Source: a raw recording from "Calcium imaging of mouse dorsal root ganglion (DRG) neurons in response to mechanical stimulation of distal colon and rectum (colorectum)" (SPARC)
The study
The authors image whole DRGs still connected to the colorectum ex vivo, to characterise the mechanical and chemical sensitivity of colorectal sensory neurons and map where they lie in the ganglia.

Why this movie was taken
It is one of many recordings made across mice, ganglia and stimuli. This is the L6 DRG of a female mouse, 20.1 weeks, zymosan group. VGLUT2 sensory neurons express GCaMP6f (brighter when calcium rises); imaging is widefield. Judging from the file name, the stimulus is probably graded colorectal distension, in steps from 15 to 60 mmHg; onset times are not recorded. Top panel: fluorescence as deposited, reduced in size. Bottom panel: the same field, aligned, showing each spot's rise over its baseline relative to its surroundings (black none, white 5%), lightly smoothed. It hides changes shared by the whole field; focus shifts, movement or debris can light it up, and rings or crescents are probably dust on the optics. 175 of 2100 frames are kept (one in 12), covering about 35 s (timed from this mouse's other recordings), so brief events can be missed. Scale not recorded. Only a small share of the neurons serve the colon, and the recording may be uneventful.

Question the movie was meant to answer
Do any neurons in this ganglion change their calcium signal during colorectal distension, and if so, where and when?

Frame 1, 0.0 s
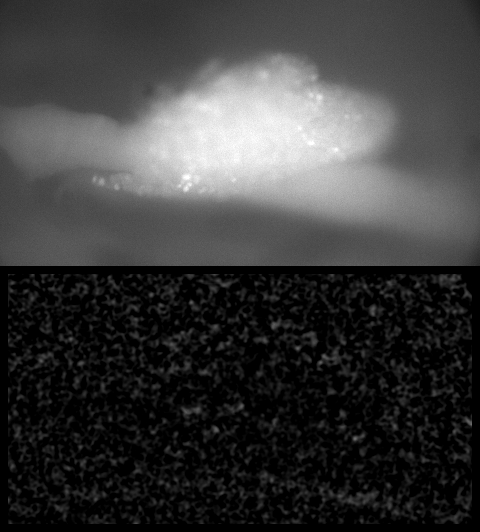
The L6 ganglion holds the cell bodies of sensory neurons whose axons run out to the pelvic viscera, including the colorectum, and centrally to the spinal cord. It appears as a bright, cell-packed swelling between two paler bundles, its nerve and root, although the frame does not show which is which. In VGLUT2 neurons GCaMP6f reports calcium. Stretching the colorectal wall opens mechanically gated channels in afferent endings. If the endings reach threshold, spikes travel to the ganglion and can invade the soma, where voltage-gated channels admit calcium, so a responding cell should brighten quickly and fade more slowly. Graded distension, the probable stimulus, would test which cells respond and at what pressure; zymosan, an inflammatory agent, is known from other work to sensitise such afferents.

For now the ganglion looks to be at rest. Small, round somata stand out along one margin and toward one end, but that steady brightness may reflect high GCaMP expression, raised resting calcium in stressed cells or simply a superficial position, so it is not evidence of firing. Relative to baseline, only faint speckle appears, as much outside the ganglion as within it, and no soma-sized rise is convincing. The diffuse glow probably comes from deeper, out-of-focus neurons, whose responses would be harder to resolve.

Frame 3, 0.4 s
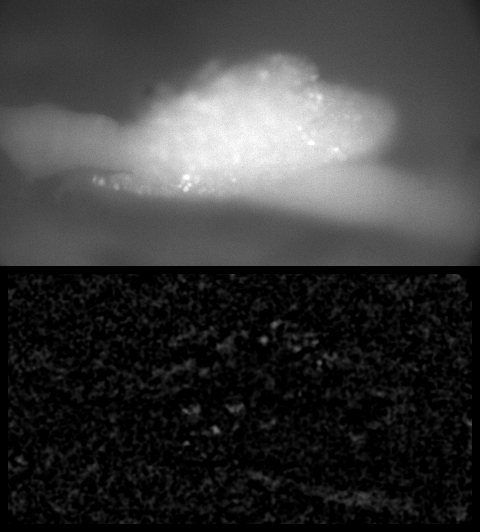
One neuron in the lower-middle part of the ganglion may already hold a little extra calcium. Its compact, soma-sized rise, roughly 1% above baseline, is the clearest signal inside the ganglion and lies clear of the bright somata on the lower margin. A rise that size is too small to call a response yet, but a few spikes invading the soma would produce one.

The other faint rises look less like firing. Several coincide with somata near the upper margin that were already bright, and they come up together with a faint streak along the edge of the adjoining bundle, where no cell bodies are visible. The outline of the ganglion has not moved, so a tug on the tissue is not needed to explain them; a small, fixed difference from the baseline position or focus would. Two crescent-shaped patches in the middle are probably dust. If afferents are being recruited, single cells should climb well above these rises and then decay independently of one another.

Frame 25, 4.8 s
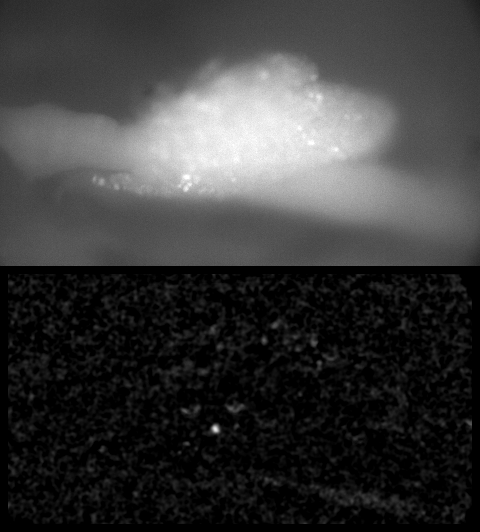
One neuron in the lower-middle part of the ganglion now gives a convincing calcium response in two stages. Its soma first rises to about 2% above baseline near 1.0 s and partly clears by 2.2 to 2.4 s. It then climbs from about 2.6 s to a peak near 4.0 s, about 4% averaged over the soma, and has lost roughly a quarter of that by 4.8 s. The rise is confined to one compact spot while its neighbours, the crescents and the bundle-edge streak barely change, and the ganglion has not been displaced, so movement cannot account for it.

Probably a first few spikes, then a longer burst, invaded the soma and opened voltage-gated calcium channels, with pumps and buffers clearing calcium in between. With no recorded onset time, it could be a colonic afferent reaching threshold or a spontaneously firing neuron. Because nothing yet shows a pull on the attached tissue, spontaneous firing is a serious possibility; responses repeating with later pressure steps would argue against it.

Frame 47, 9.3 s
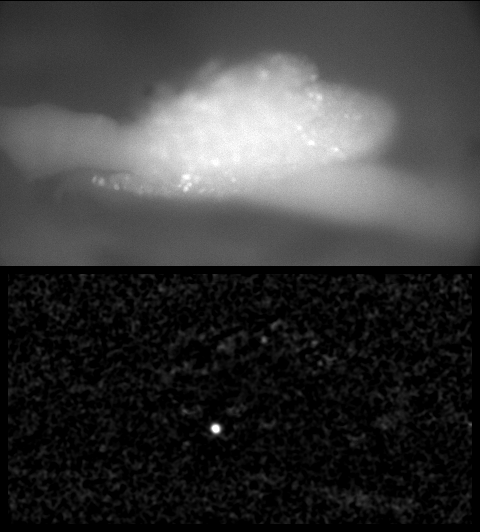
The responding neuron in the lower-middle ganglion is still taking in calcium faster than it clears it, and a second neuron is beginning to stir. The first cell holds through about 7 s, then grows, and by 9.3 s its centre is at the top of the 5% scale, so its true peak is hidden. The dip at 4.8 s was therefore only a pause in a longer response. Because single brief bursts fade quickly in GCaMP6f, this build-up probably means repeated spikes whose calcium is summing.

The ganglion itself is nudged slightly from about 6.0 s and stays there. A second dataset from the same preparation used pressure steps of 5 s (PMC6513768), and in another distension recording of this ganglion it moves at nearly the same time, so the nudge probably marks the first step pulling on the attached nerve. A soma just below the bright one near the upper margin rises barely above speckle at 6.2 to 6.4 s and more clearly, to about 1%, near 8.1 s, fading by 9.3 s. A colonic afferent weakly driven by low pressure would behave this way. The first neuron was already active before the nudge, so this step did not start it.

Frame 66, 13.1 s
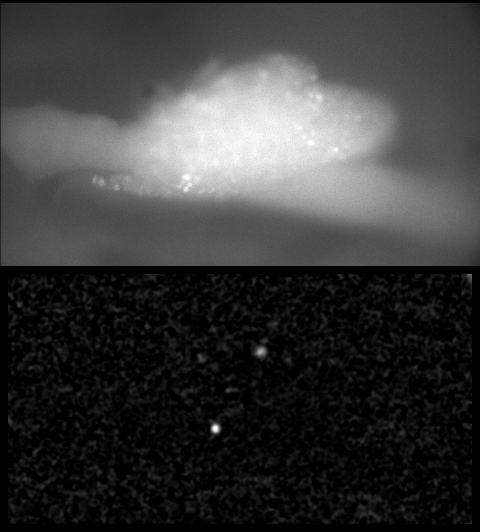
A second neuron is now taking in calcium in bursts while the first begins to clear some of its load. It lies just below the bright soma near the upper margin. It rises from 9.9 s to about 3% above baseline by 10.7 s and has lost about three quarters of that by 12.5 s. From 12.9 s it climbs again, reaching about 2.5% at 13.1 s. A quick rise and slower fall fit bursts of spikes whose calcium is then cleared.

The ganglion slips back to its first position at about 10.6 s and is pulled again, further, from 12.5 s. The same movements occur at these times, to within half a second, in another distension recording of this ganglion, so they probably mark the end of one pressure step and the start of the next. The second burst begins within about 0.4 s of that pull, as expected of a stretch-sensitive colonic afferent; the first began late in the earlier step, so a colonic contraction or spontaneous firing may have set it off. Faint rises also emerge by 13.1 s in two other somata, one toward the rounded end and one on the upper flank.

The first neuron stays near the top of the scale until about 12.1 s and is dimmer by 13.1 s, so it does not respond to the pull by taking in more calcium.

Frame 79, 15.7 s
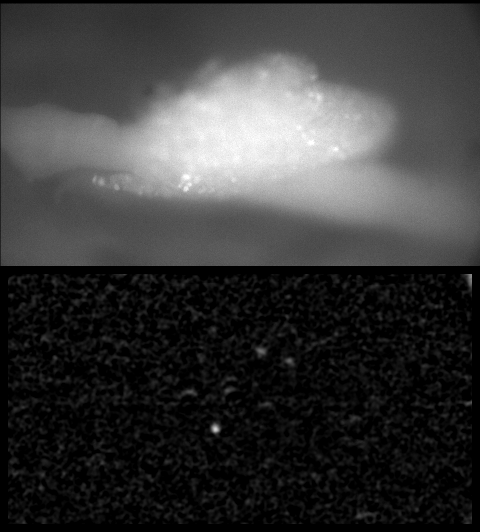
A third neuron has joined the second, and both rise while the colon is probably held at the new pressure. The second cell peaks at 13.5 to 13.9 s, about 3.6% above baseline, is falling by 14.3 s and keeps under half of that at 15.7 s. The third lies a short distance from it, toward the ganglion's rounded end. It started to rise within about 0.2 s of the second, at 12.9 to 13.1 s, but climbs more slowly, peaks at about 2.4% near 14.9 s and has lost half by 15.7 s. After 13.1 s the ganglion stays still in its displaced position, so these rises and falls are calcium changes, not movement.

Starting together at the pull and fading while it is held fits two stretch-sensitive afferents that adapt, their spike trains slowing so that pumps and buffers can lower calcium. A fourth soma, on the upper flank, rises to about 1.2% at 13.3 s and sinks back by 14.5 s, perhaps a brief, weak burst to the same pull.

The first neuron behaves differently: it has been losing calcium since about 12.3 s, falling by roughly a third to 15.7 s, so its firing has probably slowed while the others were being recruited.

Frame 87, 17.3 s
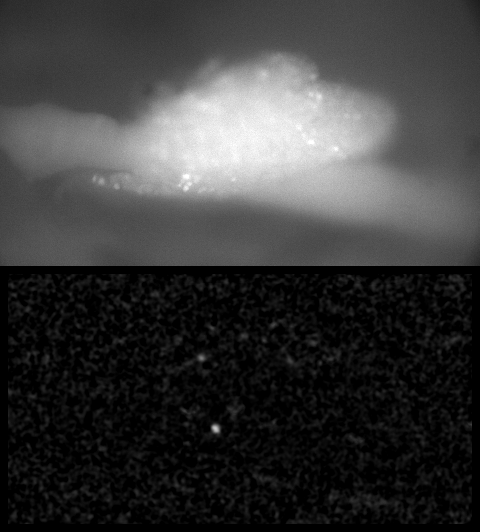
A fourth neuron is now taking in calcium more strongly while the second clears its own. It lies on the ganglion's upper flank, directly across from the first neuron and away from the rounded end. Having risen weakly near 13.3 s and fallen back, it climbs again from about 15.5 s to nearly 2% at 16.7 to 16.9 s. It is only slightly dimmer at 17.3 s, when the ganglion springs back toward its original position, so the displacement is not what lights it up.

The third neuron was not simply fading at 15.7 s: it recovers to about 1.8% near 16.5 s, then halves by 17.3 s. Much of that fall comes before the tissue moves back, so it fits a second brief burst whose calcium is being cleared. The first neuron holds a reduced load of about 3% without clear further decay, suggesting that spiking is still offsetting extrusion.

The return of the ganglion probably marks the end of the pressure step. The second and third neurons have fired within it and adapted; the fourth began its larger rise about three seconds into it, which points to a high threshold, a slow response to stretch, or activity unrelated to the step.

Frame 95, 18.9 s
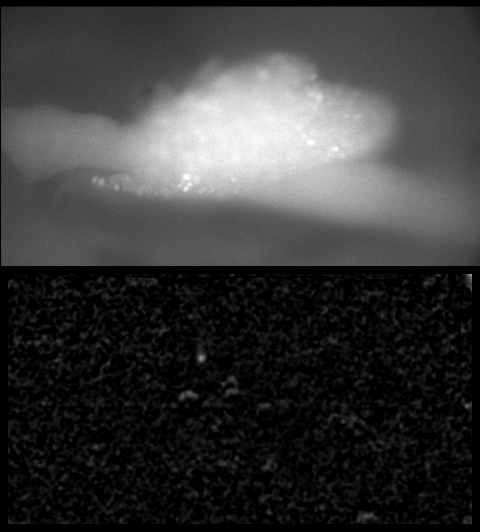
The first neuron has apparently stopped firing and is clearing its calcium, ending a response that lasted well over ten seconds. Its soma is still at about 3% at 17.7 s, falls to 1.2% by 18.5 s and is close to background by 18.9 s. A fall over about a second suggests that spikes no longer admit calcium while pumps and buffers remove what is left. Nearly all of it happens while the ganglion lies back near its original position, and the fourth neuron stays bright throughout, so a shared disturbance is unlikely.

The cell goes quiet in the gap between two displacements, when pressure has probably been released. It was active before the first displacement, however, and lost calcium during the second, so its silence is more likely the end of a spontaneous bout than a stretch response switching off.

The second and third neurons sink almost to background, as released afferents should. The fourth holds nearly 2% for a second and a half after the return, so its calcium does not depend on continued pull. At 18.9 s the ganglion is pulled again, further than before, probably the start of a third step. The bright soma near the upper margin stays faint and follows tissue position, so it is not firing.

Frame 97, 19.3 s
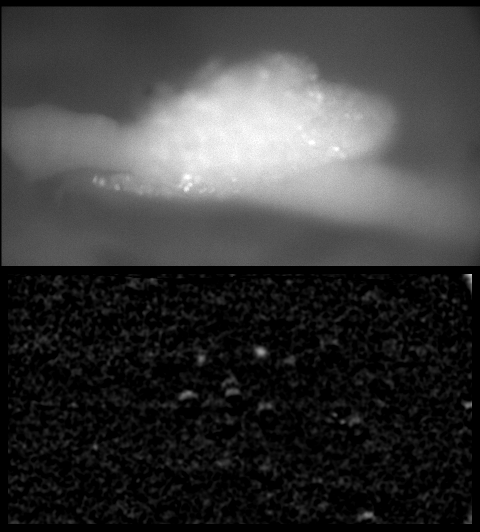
The second neuron, just below the bright soma near the upper margin, fires again almost as soon as the ganglion is pulled. Displacement begins at about 18.9 s; the soma starts to brighten within about 0.2 s and by 19.3 s is the brightest in the ganglion, at about 2.4%. A climb over about 0.4 s fits a fresh burst of spikes opening voltage-gated channels faster than pumps can remove the calcium. The displacement itself is complete by 18.9 s apart from a slight creep, so the continuing climb is not movement.

The third neuron, toward the rounded end, rises alongside it to about 1%, so it too is probably starting to fire. The fourth stays close to its previous level, and the first continues to lose the last of its calcium.

The second neuron also began a burst within about half a second of the pull at 12.5 s. Two bursts locked to two pulls point to a stretch-sensitive colonic afferent answering successive pressure steps. Spontaneous bursting now looks a poorer explanation, although the burst near 10.5 s did not begin at a pull.

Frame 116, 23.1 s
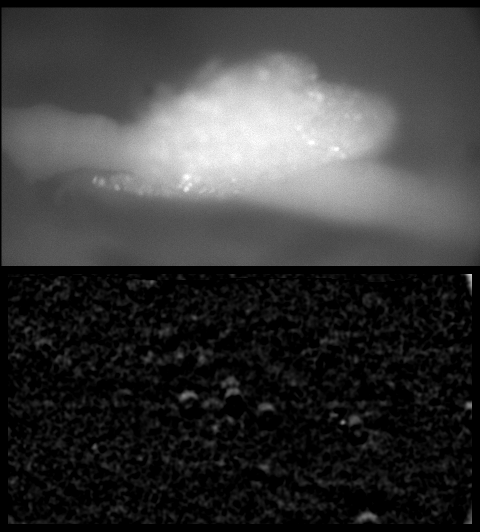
The second and third neurons peak and then clear their calcium while the ganglion is still held in its displaced position. The second reaches about 3% at 19.5 to 20.1 s and declines over the next three seconds to about 0.5%. The third started with it but climbs more slowly, to about 2.4% near 20.3 s, and is below 1% by 21.3 s. The crescents, which mark the displacement, stay bright throughout, so the two somata fade because their firing slows, not because the tissue moves. Decline during a maintained pull fits afferents adapting to held pressure.

The pair rose together in the same way at 12.9 s, with the third again peaking later. A common stretch stimulus explains that order without any signal passing between them. Direct coupling is possible: after colonic inflammation about 12% of mouse ganglion neurons were coupled to another neuron, against under 1% in controls (PMC4602093), but nothing here tests it.

The fourth neuron holds 1 to 1.5%, blurred among displaced structures, with no clear decay. The first sits at background from about 19.9 s, then begins a small new rise at about 22.9 s, reaching roughly 1% at 23.1 s.

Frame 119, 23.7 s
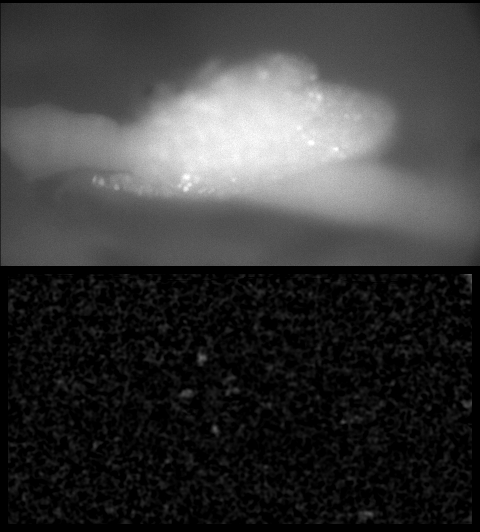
The first neuron is taking in a little calcium again. After more than two seconds at background, its soma in the lower-middle ganglion rose to about 1% at 23.1 s and holds that level to 23.7 s. It is therefore a small new response, probably a few spikes, and not calcium left over from the long one. It began while the ganglion was still displaced and continues as the ganglion springs back after 23.5 s, so movement does not explain it.

The fourth neuron, across from it on the upper flank, keeps its rise at about 1.4% through the same return. A signal that stays in place and at the same strength while the crescents and the bright spot near the rounded end shrink sharply belongs to the cell and not to dust or position.

The return probably marks the end of the third pressure step. The second and third neurons show no new rise as pressure presumably falls, so they respond to stretch being applied and not to its removal.

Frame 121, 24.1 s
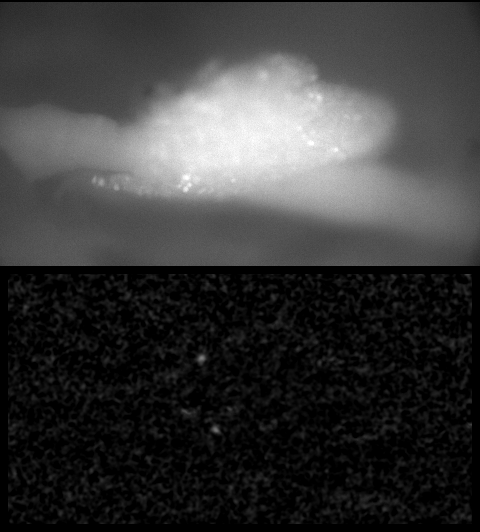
The first neuron's small new response is still growing, and the fourth keeps its calcium. The first rises from about 1.0% at 23.7 s to 1.4% at 24.1 s, a slow, slight climb that fits a few spikes adding calcium faster than it is removed. Its earlier load had been fully cleared before this rise began, so neither slow extrusion nor calcium released from mitochondria after the long response is needed to explain it.

The ganglion is settling back toward its original position, and the crescents fade and change place relative to it. The two soma-sized rises stay with the tissue while that happens, which confirms that they come from cells.

If the colon is between pressure steps, as the return of the tissue suggests, the first neuron is firing when stretch is low, whereas the second and third, which fired at each of the last two pulls, are at background. That contrast supports spontaneous activity in the first and stretch-driven activity in the pair.

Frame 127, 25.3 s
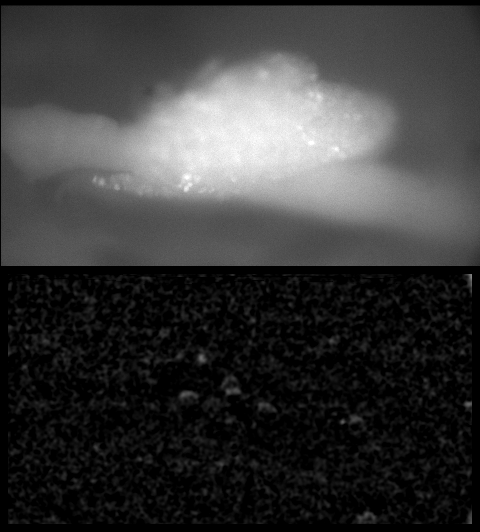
The first neuron clears the calcium from its small second response, while the fourth keeps its own. In the lower-middle ganglion, the first neuron's signal holds near 1.4% until about 24.3 s, falls to 0.4% by 24.9 s and is in the speckle by 25.3 s. The fall comes while the ganglion is almost still and the fourth neuron across from it stays nearly constant, so a shared movement is an unlikely cause. Spiking has probably stopped, letting pumps restore resting calcium within about a second, as at 18 s.

The fourth neuron is steady at 1.6 to 1.8% with the ganglion close to its original position. Before 12 s the same soma showed no rise in that position, so its calcium has genuinely been reset to a higher level. Low-rate firing balanced by extrusion, or a lasting shift in resting calcium, could do this.

The crescents that appear at 25.3 s arrive as the ganglion starts to be pulled a fourth time. The second and third neurons are still quiet at that moment.

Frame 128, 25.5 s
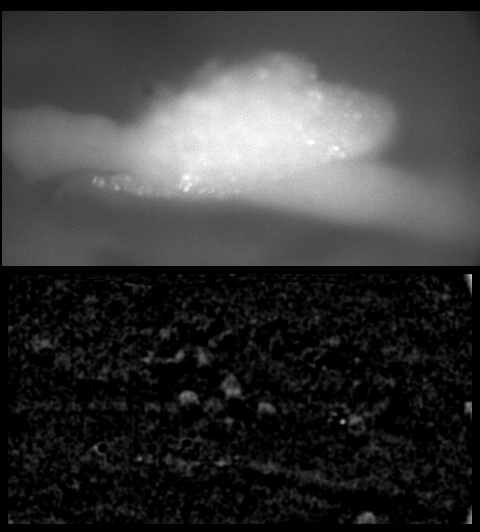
The ganglion is pulled further than at any earlier time, and no neuron has yet clearly responded. Within about 0.2 s the displacement doubles. The crescents strengthen together, a streak returns along the edge of the adjoining bundle, where no cell bodies are visible, and some bright somata near the upper margin blur. The tiny bright spot toward the rounded end intensifies beside a dark patch, as expected if a bright soma has been displaced rather than loaded with calcium.

The fourth neuron's signal becomes more spread out, but with the tissue moving this cannot be read as calcium clearance. The first and third neurons show no convincing rise; the second is only just at the edge of the speckle.

Because the ganglion is still connected to the colorectum, distension can tug on it through the nerve. This is the fourth pull, each larger than the last and each about 6.3 to 6.5 s after the one before, and other distension recordings of this ganglion move in the same pattern at nearly the same times. It therefore probably marks the start of the fourth and highest pressure step, although the pressure itself was not recorded.

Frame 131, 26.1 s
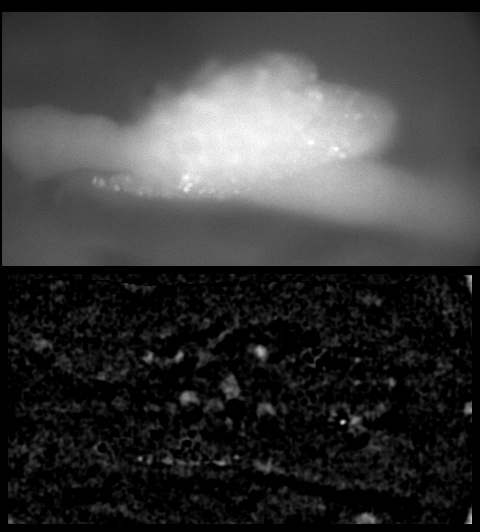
The second neuron, just below the bright soma near the upper margin, bursts again as the largest pull takes hold. Its soma is barely above speckle at 25.5 s, at about 1% by 25.7 s and nearly 3% at 26.1 s, while the displacement is almost complete by 25.5 s and the crescents change little. A climb over about half a second again fits spikes invading the soma and admitting calcium faster than pumps remove it. It has not begun to fall.

The row of small spots along the lower margin, and others on the ganglion's outline, came up with the displacement and hold steady with it, so I do not count them as firing cells.

This is the third pull in succession that the second neuron has answered, each time beginning within about half a second. Its bursts at 12.9, 19.1 and 25.7 s are spaced like the pulls, which is what a stretch-sensitive colonic afferent should do and what spontaneous bursting would rarely do. The third neuron shows only a faint, unsteady rise so far, and the first stays silent.

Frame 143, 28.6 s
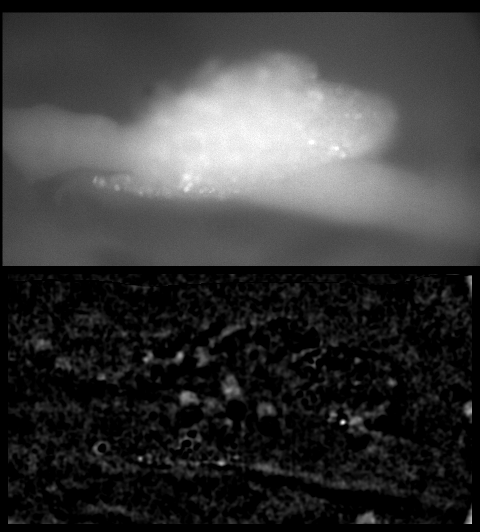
The second neuron clears its calcium while the pull is still held, and the third fires a smaller burst. The second falls from nearly 3% at 26.1 to 26.4 s to 1.6% by 27.0 s and about 0.5% by 28.2 s, whereas the crescents that track displacement barely change. Its firing therefore slowed soon after the pull was complete, a faster fade than during the previous two pulls. Stronger adaptation is one explanation; contraction or altered wall tension at high pressure is another.

The third neuron, toward the rounded end, peaks at about 1.6% near 27.0 s, dips by 27.8 s and rises weakly again near 28.2 s before fading. It has now fired during each of the last three pulls, and each time peaked about a second after the second neuron. A slower or less direct transmission of stretch to its ending could produce that delay.

The fourth neuron's patch on the upper flank keeps about its earlier strength but is blurred among displaced structures, so only a maintained level can be claimed. The streaks along the ganglion and bundle edges are displacement. The first neuron stays silent.

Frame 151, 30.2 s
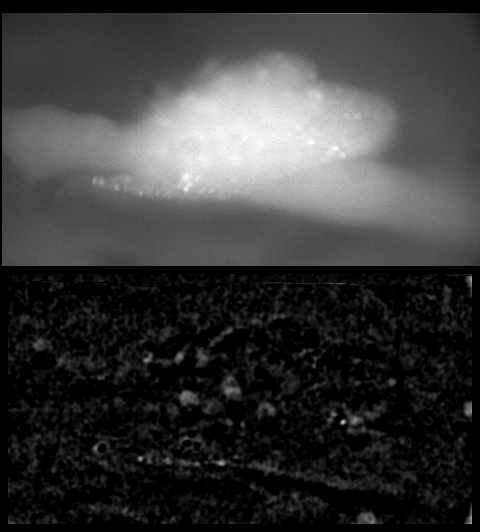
The responding neurons have gone quiet although the ganglion is still held in its most displaced position. The second neuron, just below the bright soma near the upper margin, sinks from about 0.5% into the speckle, and the third, toward the rounded end, does the same. If pressure is still applied, as the held displacement suggests, both have adapted to the point where somatic calcium no longer shows their firing. Low-rate spiking could continue unseen. The first neuron also remains silent.

What remains bright hardly changes. The central patches, the lower-margin row of somata and the upper-flank streaks hold their places, many beside dark partners, and dim slightly together at 30.2 s. Tissue resting in a displaced position explains this better than many neurons holding steady calcium. The fourth neuron's patch, among the upper-flank signals, is about as strong as before the pull, so its raised level is probably maintained underneath.

The distinction matters for the experiment: the many static lights are the mechanical effect of distension on the ganglion, while the brief rises in two somata at the start of the pull are its neural effect.

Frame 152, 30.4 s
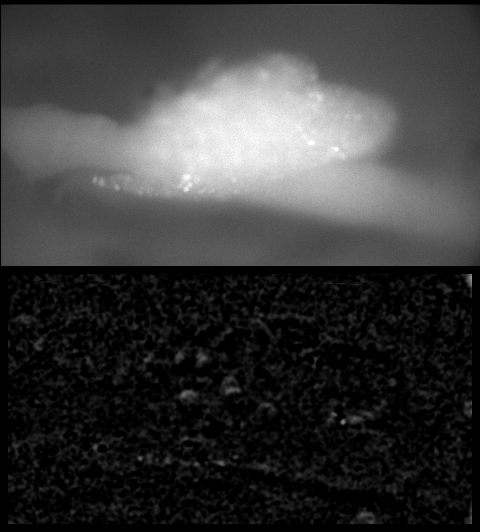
No neuron starts or ends a burst here; the ganglion springs back most of the way toward its earlier position. Within about 0.2 s the lower-margin row of somata, the upper-flank streaks, the central patches and the streak along the adjoining bundle all weaken together, while the somata look slightly crisper. Calcium extrusion would not be expected to dim many cells and a cell-free bundle edge in step, so displaced tissue, not held calcium, made those signals.

The fourth neuron's patch on the upper flank stays close to its earlier level while the patches around it dim. The first, second and third neurons stay in the speckle, so none of them answers the release.

The pull lasted about five seconds, as the earlier ones did, and its sudden end matches the release at the same time in other distension recordings of this ganglion. Falling pressure easing the tug on the attached nerve is therefore the likeliest cause, although pressure was not recorded.

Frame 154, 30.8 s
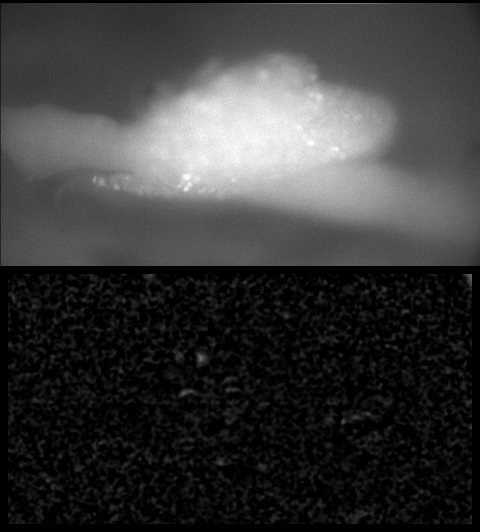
The fourth neuron, on the upper flank, still holds its extra calcium as the ganglion settles back. Its compact, soma-sized rise keeps roughly the same strength, about 1.3 to 1.5%, from 30.4 to 30.8 s and becomes the clearest signal in the ganglion, while the lower-margin somata, the bundle-edge streak and the central crescents all fade. It had the same strength before the last pull, so the level has outlasted that pull and its release. Its weaker neighbour on the same flank dims with the rest and was probably displaced tissue.

The rise does not clearly grow, so this is not a fresh burst. Low-rate spiking balancing extrusion could maintain it, as could a lasting shift in resting calcium. Calcium that ignores both pull and release is not what a simple pressure-coding afferent would show.

The other three neurons show no convincing rise, and the second and third remain quiet after release, as they did after earlier ones.

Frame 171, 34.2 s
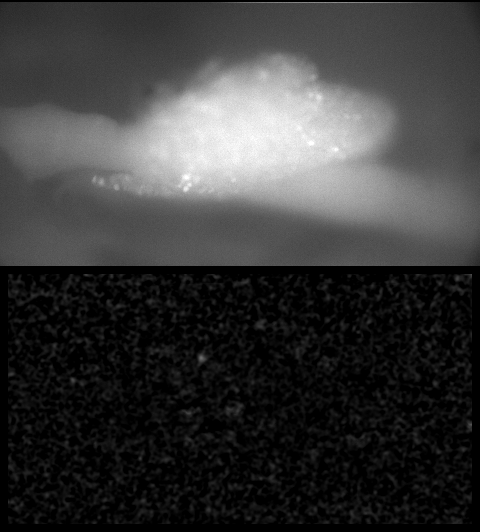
The ganglion ends the interval almost silent, with only the fourth neuron, on the upper flank, still holding extra calcium. Its soma-sized rise keeps its place at about 1.4 to 1.6% from 30.8 to 34.2 s, while the central crescents weaken by about 32 s and the ganglion lies still. The level is much the same as since about 17 s, so this is a plateau of more than 15 s and not the tail of a burst. Low-rate spiking balanced by extrusion, or a lasting shift in resting calcium, could hold it; a persistent local change in position or focus is less likely, because no other soma changed with it.

The first and third neurons stay in the speckle. The second has been quiet for about seven seconds, longer than the interval between its earlier bursts, and the ganglion has not been pulled again. Silence in the absence of a pull is what a distension-driven afferent should show. The second and third neurons therefore remain the best candidates for colonic afferents in this ganglion, although without a pressure record the link rests on timing.

